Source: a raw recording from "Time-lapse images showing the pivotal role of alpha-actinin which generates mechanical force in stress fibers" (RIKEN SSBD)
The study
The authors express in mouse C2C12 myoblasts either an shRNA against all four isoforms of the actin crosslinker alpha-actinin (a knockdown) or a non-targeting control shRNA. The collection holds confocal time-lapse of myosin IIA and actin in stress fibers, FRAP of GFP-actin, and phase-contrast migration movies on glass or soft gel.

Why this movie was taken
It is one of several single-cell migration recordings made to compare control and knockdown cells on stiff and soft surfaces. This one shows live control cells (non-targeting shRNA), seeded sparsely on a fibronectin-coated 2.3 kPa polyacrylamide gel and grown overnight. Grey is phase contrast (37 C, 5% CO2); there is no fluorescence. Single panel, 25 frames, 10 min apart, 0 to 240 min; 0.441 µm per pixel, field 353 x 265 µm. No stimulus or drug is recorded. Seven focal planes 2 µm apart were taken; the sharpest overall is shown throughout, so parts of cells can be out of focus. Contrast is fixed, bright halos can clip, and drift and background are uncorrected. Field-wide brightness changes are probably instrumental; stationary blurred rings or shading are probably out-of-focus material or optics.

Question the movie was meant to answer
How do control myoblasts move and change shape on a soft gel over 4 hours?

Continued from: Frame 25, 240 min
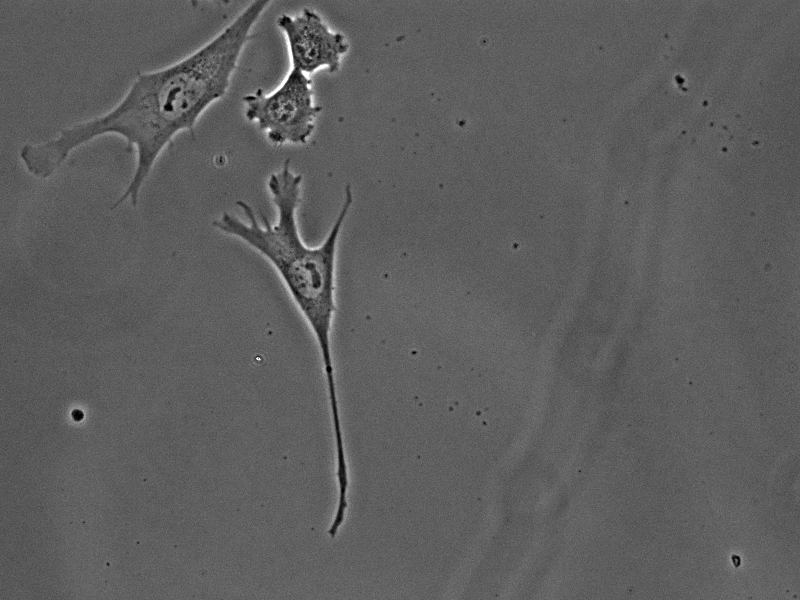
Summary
These control myoblasts crawled by pushing out ruffled fronts, probably through actin assembly, while myosin II pulled the body against anchored rears. The smaller cell's nucleus covered about 45 µm in the first 50 min, the larger cell's about 22 µm as it chose between lobes. Crawling was then interrupted by mitosis. The larger cell rounded by 70 min, was cleft in two by 80 min, and its daughters were re-adhering by 100 min. From 110 min the tail-inheriting daughter spread a lamella where the mother's rear had been. The daughters pulled apart until their link thinned at 150 min and parted by about 160 min. The smaller cell slowed, snapped its tail by 140 min, rounded by 190 min, was in two by 200 min, and its daughters had spread by 240 min. Both earlier daughters then crawled behind branched fronts. Loss and return of adhesion thus probably gated migration, while long processes released late, stepwise or by breaking.

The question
Partly answered. On soft gel, undivided control myoblasts polarize and crawl at up to about 10 µm per 10 min, and one daughter briefly exceeded 20 µm per 10 min once its bridge parted (160–170 min). Lobed fronts are repeatedly lost and rebuilt around concave, probably tense edges (0, 50, 190 and 240 min). Rear release is poor: tails stretch beyond 150 µm (50 min), slide stepwise (80–110 min) or snap (by 140 min). Direction can reverse: one daughter opposed its mother's course and its sister later turned back. However, only two cells start the movie and both divide, so undisturbed interphase migration lasts about an hour for one and under three hours for the other. Three other control recordings on this gel share the branched fronts and long tails, but no completed division was evident, so this one is unusually dominated by mitosis. Without a knockdown or glass comparison, effects of alpha-actinin or stiffness cannot be judged. Forces and adhesions are inferred.

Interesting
1. The daughter that kept the mother's tail spread first and turned the old rear into a front (90–110 min). Retained adhesions may guide re-polarization. The events are clear, the cause uncertain: one division, plus one slower pair for comparison. Sever tails by laser during mitosis, and image paxillin and Rac activity in daughters.

2. Cells left tracks that may be reused. Dots appeared in the front's vacated footprint by 70 min, and along the tail's vacated track from 100 min; by 160 min the inherited arm had regrown to within 2 µm of the mother's tail anchor. Elsewhere, daughters respread along retraction fibres (PMC7614879) and such fibres can form vesicles (PMC11473597). The return is clear, guidance and dot identity uncertain. Label membrane and tetraspanins, and erase tracks by laser. The anchored processes did not simply set division direction: the daughter axes lay about 60° and 50° off them.

3. A tail broke by 140 min, leaving a nucleus-free fragment that shortened at a nearly steady rate, beaded by 200 min and left only a speck in view by 210 min. Contractility may persist without the body, though elastic recoil could contribute and the fragment's fate is unknown. Breakage is fairly certain, the mechanism not. Compare breakage on glass, in knockdown cells and under mild blebbistatin, with labelled actin and membrane.

